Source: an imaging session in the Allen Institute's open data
# A motor cortex neuron that fires at rest is put in charge of the water

Some neurons in motor cortex are busiest when nothing is being asked of the animal. In this session one of them was connected to a machine that delivered water when it fired during a trial. The cell was active 96% of the time before the task began, so the job looked easy. Its activity then would have won every trial, typically in under a second, although it seldom paused long enough for a trial to start.

But the cell was far quieter in the task. It was silent for the first minute, the start of a trial could interrupt it, and its bouts ended when the water came. After three minutes in control its activity jumped, which could pass for learning. Almost all of the gain came between trials, where firing earned nothing and delayed the next chance to drink. The session shows that cells in upper motor cortex can have opposite preferences for rest and task, which may limit what a brain-computer interface gets from one neuron.

## The circuit and the task

Layer 2/3 of motor cortex combines sensory and thalamic input and passes it to the deeper neurons that project to the brainstem and spinal cord. Here 21 cells were followed near the top of that layer, 125 micrometres deep in the primary motor cortex of a head-fixed male mouse nearly nine months old. The mouse made the calcium indicator GCaMP6s in excitatory neurons, and the cells were imaged about 19 times a second. Signals are given as the percentage rise in fluorescence above a cell's silent baseline. A cell counts as active when that rise is over four times the noise. Because calcium outlasts spikes, time spent active overstates time spent firing.

Each trial began with the water spout withdrawing and a tone. Whenever one chosen neuron was brighter than a threshold, the spout stepped toward the mouth. Covering 6 millimetres within 10 seconds was a hit, and a lick then released water. Otherwise the trial was a miss. After a compulsory pause of several seconds, the next trial waited until the chosen neuron had been quiet for half a second.

In published work with this task, mice improve within tens of trials, and the chosen neuron increases its activity more than its neighbours do, mainly in the second before reward (Daie and colleagues, 2026, bioRxiv preprint).

This session had three parts. For 3.4 minutes there was no task. For 7 minutes a rarely active neuron, here called the sparse cell, controlled the spout and won 8 of 28 trials. Control then passed for 19 minutes to the rest cell, which won 41 of 58. The rest cell was therefore seen with no task, as a bystander, and in charge. "Rest" means only that no task was running, since body movement and pupil size were not available.

## The task changes which cells are active

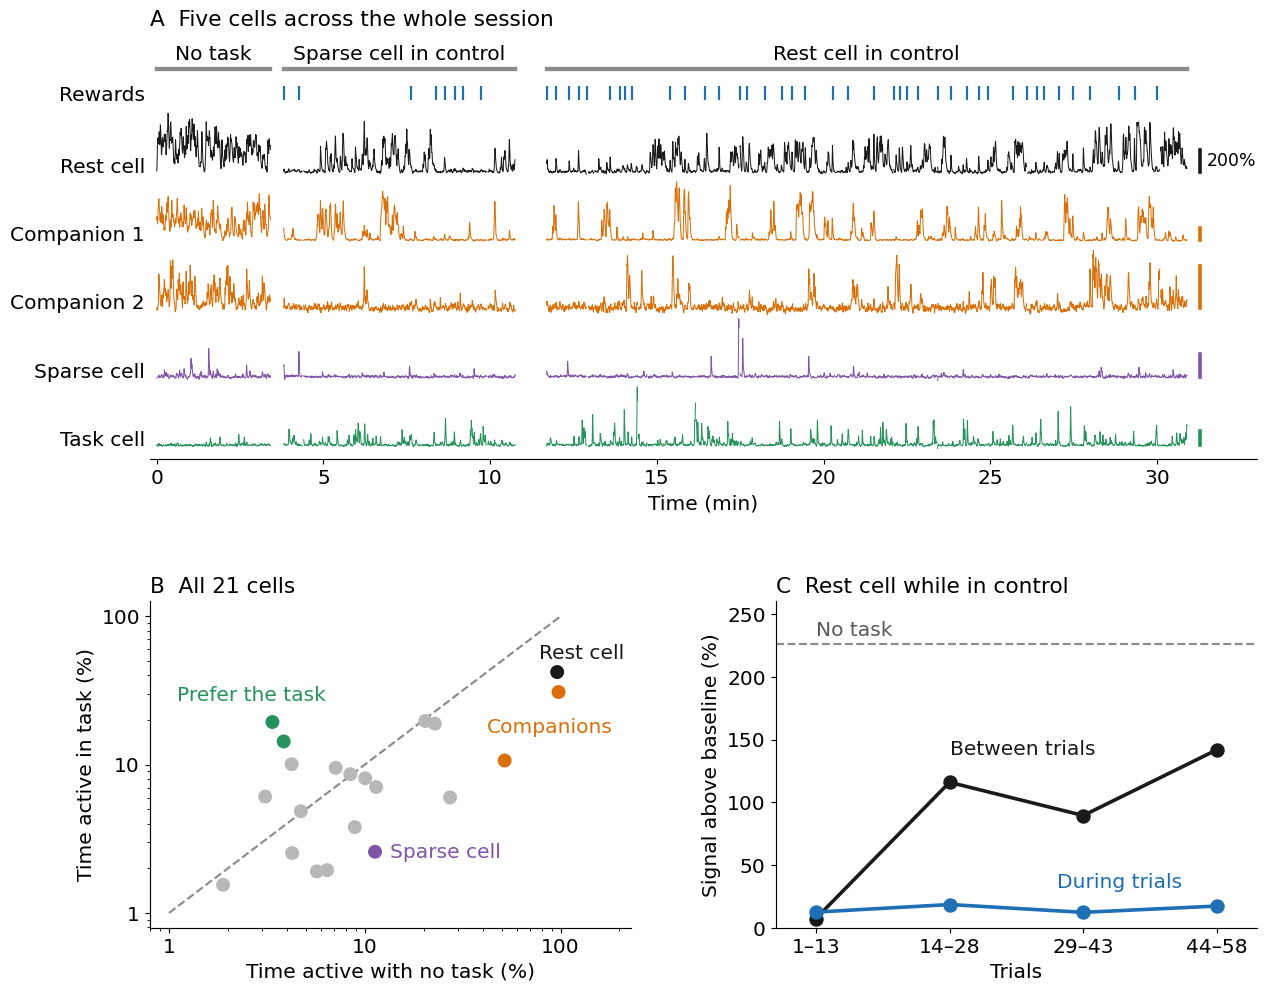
Before the task, two cells carried 64% of the summed signal of all 21. The rest cell produced about 18 bursts a minute, typically peaking 340% above baseline. They came a median of 2.7 seconds apart with no steady rhythm, so closely that the signal seldom returned to baseline. One companion cell was active 97% of the time and a second about half the time. The median cell was active only 8% of the time.

By the first trial, after a 24-second break in imaging, the rest cell had stopped, and it stayed silent for about 65 seconds. Over the whole task it was active 43% of the time, and its companions fell to 31% and 11% (panels A and B). In all, seven cells were reliably less active in the task. Two did the opposite, rising from 4% to 14% and from 3% to 19%. Twelve showed no reliable change, and the median cell stayed at 8%. In the task a few very active cells lost their dominance and a few others were recruited.

A weak opposition existed from moment to moment, even with no task. The rest cell then fluctuated with each companion (correlations of 0.30) and against the average of the 17 cells other than these three and the sparse cell (−0.28). Both relations exceeded those between time-shifted traces and kept their signs in both task periods. During long waits between trials, which the rest cell's own firing prolonged, its companions came back too. They were active 49% and 26% of the time, against 24% and 3% during trials. The other 18 cells did not clearly regain their resting pattern (correlating with it at 0.3 in those waits and 0.2 during trials).

Changes in the image are unlikely to explain this. The field shifted sideways by about 8 micrometres during the silent first minute, but the rest cell's baseline brightness held steady. The modest correlations suggest that the three cells share a permissive state, within which each bursts largely on its own schedule.

There is a precedent in deeper cells. In layer 5B of mouse motor cortex, movement reduces fluctuations in membrane potential, which lowers firing in some neurons, while noradrenaline-dependent excitation raises it in others (Schiemann and colleagues, 2015, Cell Reports). A similar mechanism could divide these superficial cells, although nothing here measures it.

## Rewards the rest cell did not earn went with its silence

The sparse cell gave nine clear calcium events before the task and only four in its 7 minutes of control. Three of its eight hits followed one of those events. The other five came within six consecutive trials when the threshold had been lowered to about 20% above baseline. Single-frame noise was about 11%, and the cell's mean signal in those trials was 10% or less. Noise and background fluorescence probably moved the spout, so that the mouse received water nearly for free.

This accident shows how the rest cell behaved around rewards that it had no part in. In the 15 seconds after the eight rewards it was active 1% of the time, against 48% for the remainder of that period (p < 0.01 against time-shifted traces). The more active companion was also quieter, at 11% against 40%, but had been just as quiet before the water came. Both cells came alive during a run of 13 straight misses and went quiet again when water returned.

The rest cell was already quiet before five of the eight rewards. It therefore seems to follow a slow state, lasting tens of seconds, as well as single events. The natural guess is that it fires when the mouse loses interest or keeps still. It was slightly more active when the brain moved less (correlations of −0.1 to −0.3), but bright cells may themselves steady the estimate of motion.

## In control, the cell fired mostly when firing was useless

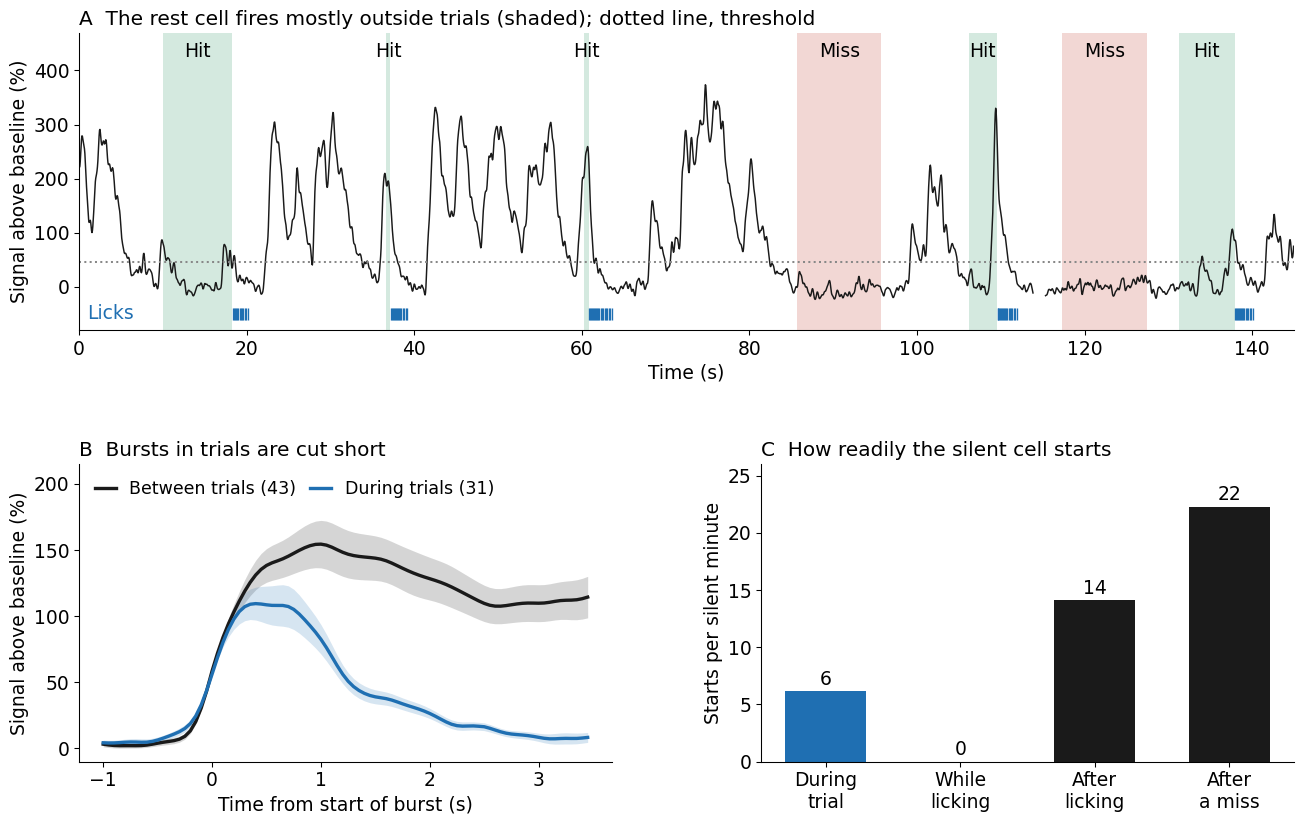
Trials took up 31% of the time that the rest cell was in control, but held only 4% of its signal above threshold. Another 94% fell in the waits between trials (panel A). Much of this imbalance is built into the rules, because a trial starts only when the cell is quiet and ends soon after it fires. A fairer comparison asks how readily the cell starts again once it has been silent for at least 1.5 seconds.

It started 6 times per silent minute during trials and 16 times between them (31 and 51 starts, p < 0.001). The rate was highest, at 22, after a miss, when the cell had just sat out 10 seconds in which one burst would have brought water (panel C). The gap appeared in both halves of the period and with stricter definitions of silence.

Leaving aside the few that came just before a tone, bursts in the two settings began alike, averaging 94% and 102% over their first half second. Then they parted (panel B). Between trials one burst led to another, in bouts with a median length of 6 seconds and a maximum of 46. During trials the median bout lasted 1.3 seconds. The spout typically made about four fifths of its steps in the last second, the mouse licked, and the activity ended. Success itself probably ended the bout, because the cell's bouts in trials had lasted a median of 4 seconds when it was a bystander. The image shook as the spout came in, which may steepen the fall, but the signal stayed down after licking had finished.

One result goes against a simple rule that trials suppress this cell. As a bystander it started about equally often during and between trials, 5.3 and 5.6 times per silent minute. The contrast arose later, and it arose because the rate between trials went up.

## Activity jumped without better control

The rest cell fired little in its first three minutes of control, with a mean signal of 11% over 13 trials. It then stepped up to 84% for the remaining 45. Between trials the signal went from 7% to 119%, while during trials it barely moved, from 12% to 16% (first figure, panel C). After the step it waxed and waned without a steady climb (rank correlation with trial number, −0.05). The new level was one the cell had already reached as a bystander, when it averaged 87% through the run of misses. The burst in the second before reward did not grow.

Performance hardly changed. The cell won 19 of the first 29 trials and 22 of the last 29 (p = 0.56), and hits did not get faster. With the step, the mean wait between trials lengthened from 6 seconds to 16, and rewards fell from 3.1 to 2.0 a minute. The published study also found longer waits, but only by about a second.

Much of the success may have needed no learning. The cell's activity as a bystander, replayed through an approximation of the spout's rule, would have won 17 of 28 trials. Among trials that it entered quietly, as the real rule demands, it would have won 8 of 18. That is 44% against the real 71%, so some benefit of being in control remains possible. Yet five of the 41 real hits had no clear burst behind them and may have come from noise or imaging glitches. Even the fastest hits were not answers to the tone. Nine took under 1.5 seconds, and in all seven with a usable signal the burst had begun before the tone, just after the machine had checked for silence.

The simplest reading is that the interface collected bursts that the cell would have produced anyway, since it started about as often in trials whether or not it was in control.

## Drinking sets off a sequence, and its last step appeared abruptly

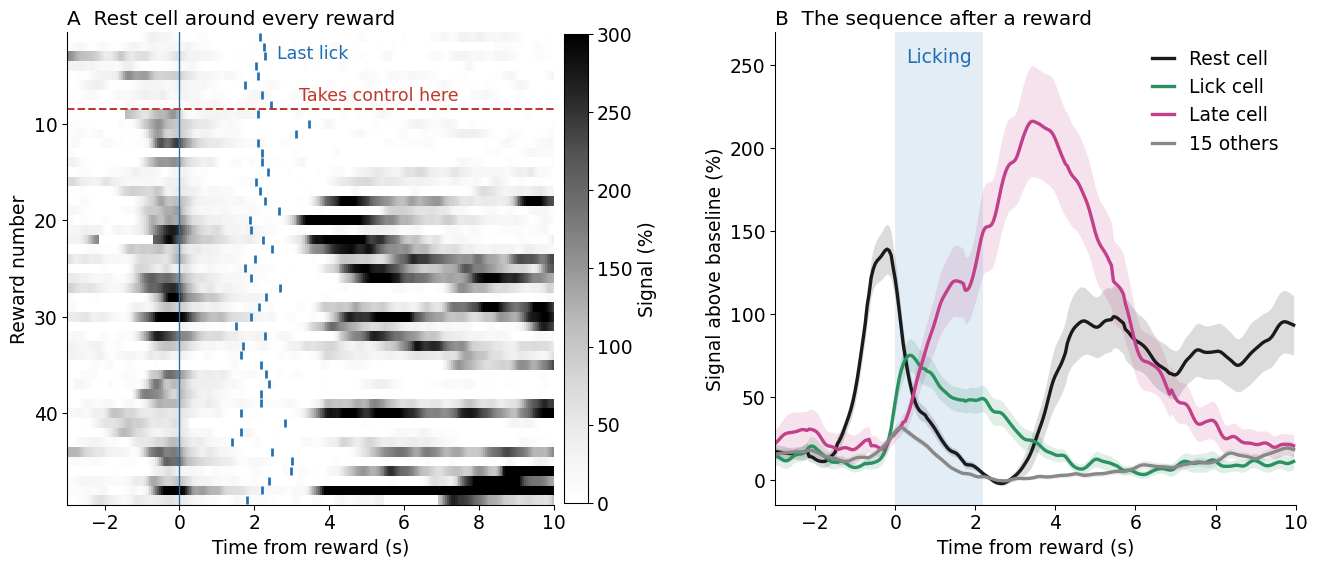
The mouse licked at about 7 licks a second for 2.2 seconds after each reward. The cells' responses overlapped, but on average peaked in order (panel B). One of the two task-preferring cells rose with the first lick, on 33 of 48 usable rewards. It peaked later when licking lasted longer (rank correlation 0.48), as a cell tied to the movement should.

Most of the field then fell quiet. Between 2 and 3.5 seconds after reward, 14 of 21 cells were below their earlier level, and seven still were after discounting the signal common to the whole field. A dip about half as deep followed misses, so part of this lull marks the end of any trial. A single late cell ran against it, usually starting during licking and peaking around 3 seconds after reward, with events of nearly 400%. It responded after 36 of 48 rewards and only 5 of 37 misses. Its timing did not follow the last lick, and it was also active 21% of the time before the task, with no reward on offer. It may accompany a mouth movement or a change of posture, and is unlikely to signal water as such.

The rest cell came last, and at first it did not come at all (panel A). It resumed firing within 5.6 seconds after only 1 of the first 17 rewards, but after 20 of the next 32 (p < 0.001, allowing for the choice of dividing point; p = 0.03 without the eight bystander rewards). It restarted a median of 3.8 seconds after reward, about 1.9 seconds after the last lick. The change came with the step in its activity, beginning with a half-minute bout after a miss.

Two explanations fit. Reward may have reinforced the state that preceded it, so that the mouse learned to settle quickly without learning when to do so. Or each reward may simply have become less arousing. Licking did not grow slower to start or shorter, which argues against plain satiety. The change was not private to the rest cell, since the second companion went from 3% active in the first task period to 21% in the last third of the second. Nor did it include every resting cell, since the first companion stayed near 30%. This session cannot choose between the two accounts.

## Trial onset brightens the field, most after a hit, and interrupts the rest cell

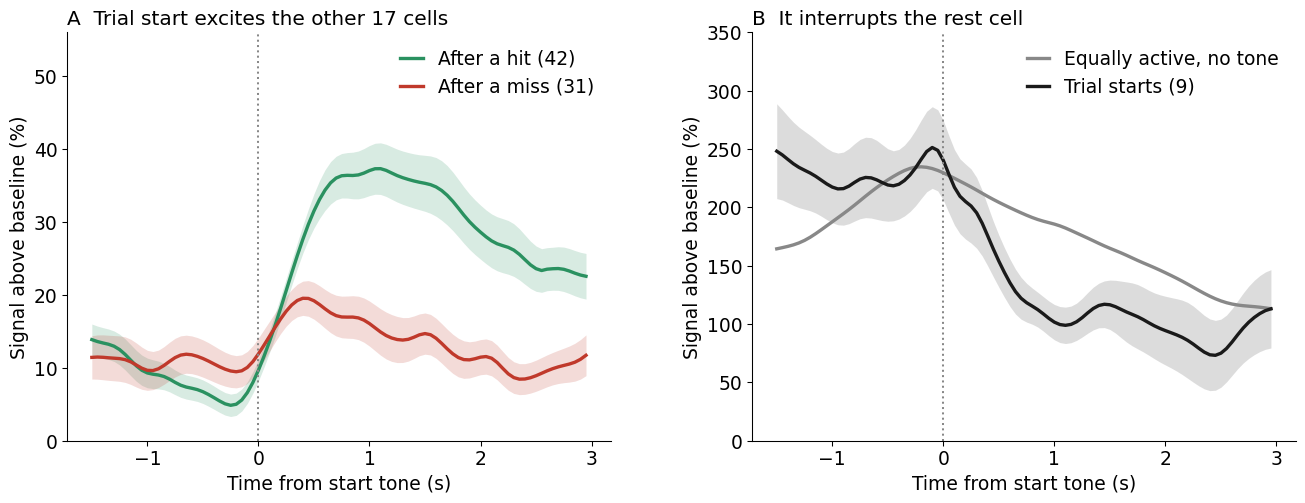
Trial onset brightened 18 of the 21 cells. The average response reached half its height in 0.3 seconds and peaked at about 1 second. Much of it was shared across the field and may come from surrounding axons and dendrites, with a few percent added by the apparatus as it switched state. Two to seven cells exceeded the shared signal, depending on how it is discounted.

The rest cell did the reverse. As a bystander it happened to be active at nine trial starts, all of them after misses. Its signal then fell from 235% to 106% in just over a second, against 178% at equally active moments with no tone (p = 0.008; panel B). The event meant to call for activity briefly interrupted it.

The field's response depended strongly on the previous trial. In the 17 cells outside the resting trio and the sparse cell, the rise averaged 27% after a hit and 5% after a miss (42 and 31 trials, p < 0.001; panel A). The difference had the same sign in all 17 and appeared in both task periods. It was not a fading trace of reward, because the response was as large after waits of over 12 seconds as after shorter ones (28% and 26%).

The likeliest cause is physical. After a hit the spout withdraws the whole way from the mouth, whereas after a miss it makes a shorter move out of reach. These cells may respond to that departure, or to the mouse's reaction, more than to the tone. Among misses, however, longer withdrawals did not give clearly larger responses, so a lasting expectation of reward remains possible.

If a strong start holds the rest cell down, success should make the next trial harder. The cell won 25 of 40 trials after a hit and 15 of 17 after a miss. That is the predicted direction, but it is weak evidence (p = 0.06), and the size of the opening response did not reliably predict the outcome of single trials.

## How far this goes

These are 21 hand-picked cells in one mouse whose earlier training is not described, with a single rest period that came first. Bright, busy cells are the easiest to pick, so the share that prefer rest cannot be extended to the layer.

One feature of the apparatus also limits the account. After each trial the program switched on a photostimulation output labelled as blue light, for 1 to 10 seconds. The cells' signals show no flash, and the records do not say whether light reached the mouse, or what had been injected into its cortex months earlier. Most of the rest cell's returns after reward began during that interval, so a light could have marked the end of the trial or acted on the cortex directly. It is not needed to explain the cell's firing, which was strongest before any trial and started about as readily in the remainder of the wait. The same output also followed the early rewards that left the cell silent.

What the session does show is that a neuron's activity at rest can be a poor guide to what it will offer during a task. Both cells given control lost more than half their active time once trials were running. When the rest cell's long bouts came back, they filled the waits and slowed the supply of water.

